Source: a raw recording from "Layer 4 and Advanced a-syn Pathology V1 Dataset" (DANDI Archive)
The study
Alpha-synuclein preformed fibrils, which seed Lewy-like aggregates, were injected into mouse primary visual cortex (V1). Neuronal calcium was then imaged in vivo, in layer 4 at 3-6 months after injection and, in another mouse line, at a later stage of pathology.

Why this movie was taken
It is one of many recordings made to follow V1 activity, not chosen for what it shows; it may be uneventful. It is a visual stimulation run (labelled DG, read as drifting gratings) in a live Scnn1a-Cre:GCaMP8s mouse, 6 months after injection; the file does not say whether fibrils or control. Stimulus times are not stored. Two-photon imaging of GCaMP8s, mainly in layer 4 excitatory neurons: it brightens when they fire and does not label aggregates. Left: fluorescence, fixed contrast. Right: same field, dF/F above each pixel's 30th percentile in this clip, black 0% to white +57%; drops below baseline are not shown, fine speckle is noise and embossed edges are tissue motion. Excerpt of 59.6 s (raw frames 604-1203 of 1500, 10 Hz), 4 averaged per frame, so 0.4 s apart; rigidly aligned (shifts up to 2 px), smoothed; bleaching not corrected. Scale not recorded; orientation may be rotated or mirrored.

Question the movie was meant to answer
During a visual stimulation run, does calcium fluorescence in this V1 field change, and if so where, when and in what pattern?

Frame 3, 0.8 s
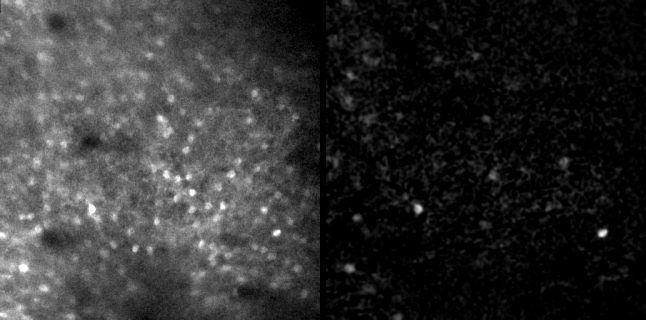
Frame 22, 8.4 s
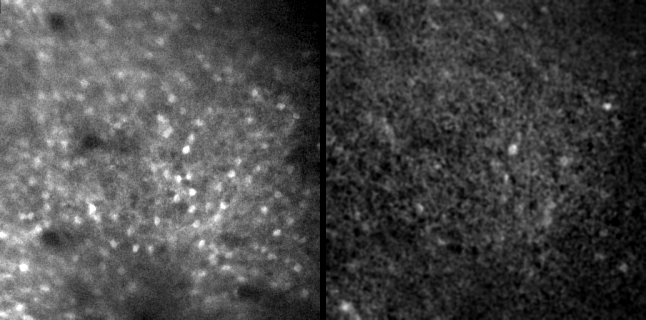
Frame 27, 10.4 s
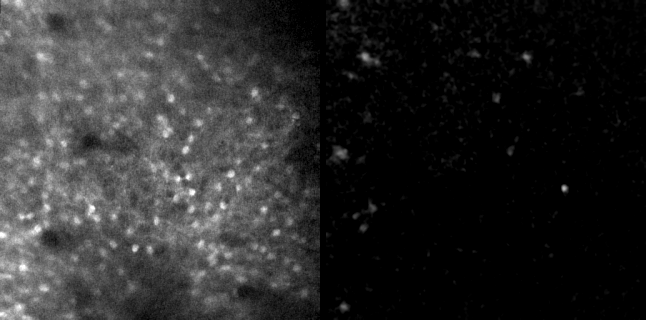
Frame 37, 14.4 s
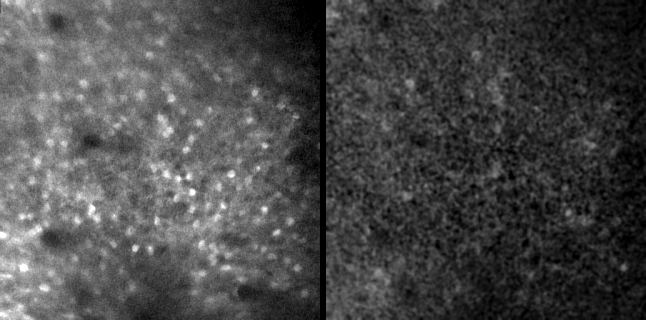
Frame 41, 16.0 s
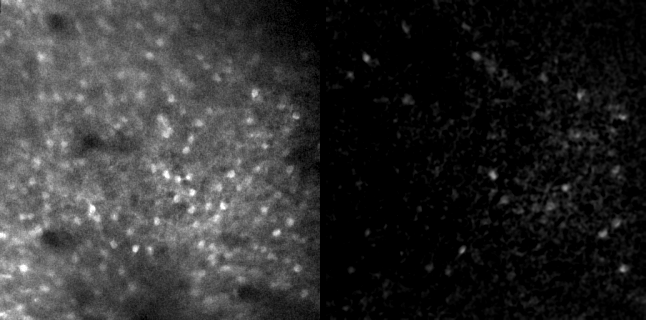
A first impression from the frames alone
One layer 4 neuron brightens about every 4 s with little drift, suggesting a hidden stimulus clock. Seen in frames and notes: this soma is above baseline at about 0.8, 4.8, 8.4, 12.4, 16.8, 20.0-20.4, 24.0-25.2, 28.8, 32.8, 37.2, 40.8, 44.8, 48.8, 52.4-52.8 and 56.0-56.8 s. That is 14 intervals in roughly 56 s, so about 4.0 s each. The brightening varies in strength and is weak at 8.4, 20.4 and 56.0 s. The notes treated this cell as following its own schedule. Inference: a fixed-period grating cycle driving one phase of every trial, such as onset, offset or the gap between gratings, would explain this better than random bursts. An intrinsic rhythm or periodic focus change is possible. I judged times by eye from selected frames and the notes, so selection bias is real.

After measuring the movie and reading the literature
A neuron marks a hidden four-second stimulus cycle
One mouse visual cortex neuron lit up in 15 of 15 consecutive four-second cycles, and about a third of its 185 measured neighbours followed the same cycle less reliably, which points to a repeating visual stimulus whose times were not saved with the file.

The first reader saw one neuron brighten about every 4 s and guessed at a hidden stimulus cycle. The rhythm is real and the guess is well supported, but the cell is not on a schedule of its own, and three things limit the claim. No stimulus log exists, one other grating run does not show the cycle, and only 600 of 1500 raw frames can be seen.

The soma, left of centre, peaks in 15 of 15 cycles; 11 of 14 intervals are exactly 4.0 s at 0.4-s resolution. Best period is 4.003 s with no drift. The 4-s fold explains 77% of its variance against at most 37% in 2000 shuffles. Neuropil, image shifts, sharpness and field brightness do not account for it. Its amplitude looked nearly constant, but 31-57% of soma pixels are at the display ceiling at the peaks. In never-clipped pixels the amplitude CV is 0.52-0.66 and R2 is 0.51. Timing is firm; constancy is not.

The cycle is shared: 58-67 of 186 somata are locked, about 2 expected by chance. In other movies, grating mouse 1271 has 31-35 of 141 locked cells, and three spontaneous runs have 0, 1 and 0. Grating mouse 1805 has 5-7 of 194. I checked that this negative means something: the 1271 waveforms, added to 1805 traces, were detected in 46 of 60 cells. That mouse may have had poor visual drive or another protocol; this is untested.

Timed from each recording's start, the field means of mice 1159 and 1271 agree in phase, at 0.11 and 3.98 s of the 4-s cycle, each uncertain by about 0.4 s. Field-mean locking alone is weak (p=0.037 and 0.018), and such a match could occur by chance about 1 time in 15. Both movies also hold a later group near 1.2 s, with 15-16 and 6 cells; 9 of 15 and 5 of 6 keep that timing without neuropil subtraction. Averaging and excerpting treat all six movies alike and do not create the cycle in spontaneous runs.

The biology is inferred. The population rises from about 2.5 s and peaks near the cycle boundary, as if gratings filled the second half; this soma rises just after, so grating offset is the simplest reading, with onset a live rival. Direction tuning could not be tested, and the file does not say whether this mouse received fibrils.

Strong layer 4 grating responses and offset responses are already known (PMC7092962; PMC4537103). I found no paper for this dataset. What remains is practical: an unlogged 4-s cycle can be read back from the images in two of three grating runs. The full unclipped recording and a stimulus log would settle the rest.

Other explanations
(1) For the phase, not the clock: this soma is an ONSET cell and the field is brighter during the blank, about 30%. For: sharp rise, no log. Against: field mean and majority group rise from about 2.5 s and fall after 0 s, like a sustained grating response. (2) Intrinsic slow rhythm or pacemaker: about 6%. For: this cell is far more regular than neighbours, and 1805 lacks the clock. Against: no phase drift, about a third of cells share the period, two mice agree in phase, 3 of 3 spontaneous runs lack it. (3) Periodic focus or motion: about 2%. Against: R2 0.73 remains after regressors. (4) Monitor light leak, acquisition cycle of 40 raw frames, or aliased breathing/heartbeat: about 3%. Against: modulation scales with local fluorescence (r=0.84), the soma signal is phase-shifted from the field, averaging 4 frames strongly damps fast rhythms that could alias to 0.25 Hz (established knowledge), and similarly processed spontaneous movies lack it. (5) Selection of the best of 186 cells: excluded, null maximum 0.37 against 0.77.

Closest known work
Nearest opened: PMC7092962 (passages): drifting gratings in mouse V1, about 90% of layer 4 neurons respond. Same: many layer 4 cells driven in grating runs. Differs: 6.5 s gratings, 13 s blanks; the passages read do not discuss offset cells. PMC4537103 (passages): late V1 response to grating flashes, set apart there from 'the well-known OFF response'; differs in brief flashes and layer 2/3. PMC5519560 (passages): neuropil answers gratings more reliably than somata, so a soma more regular than its neuropil is unusual by that standard. PMC6971207 (passages): Scnn1a-Cre layer 4 imaging with gratings; habituation, not offset timing. PMC8643497 (passages): alpha-synuclein seeding with calcium imaging in S1, no gratings. PMC5955581 (abstract only): tuned and untuned V1 cells. Left as new: only the recovery of this recording's 4-s cycle and one cell's cycle-by-cycle timing.

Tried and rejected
Neuropil over-subtraction as cause (coefficients 0-1.3). Motion and sharpness regressors. Other periods of 6-25 frames: only 10 and its multiple 20 stand out. Trial similarity to recover grating order: lag-1 similarity 0.28-0.36 vanished after baseline subtraction, all lags near 0, so order and tuning cannot be judged. 140 of 186 somata peaking near 0.25 Hz overstates locking through neuropil; permutation counts used. 'Nearly constant amplitude' from my first draft is withdrawn because of display clipping. 'Phases agree within 0.15 s' is replaced by intervals about 0.4 s wide each way. A check crashed on an indexing error and was rerun as a check.

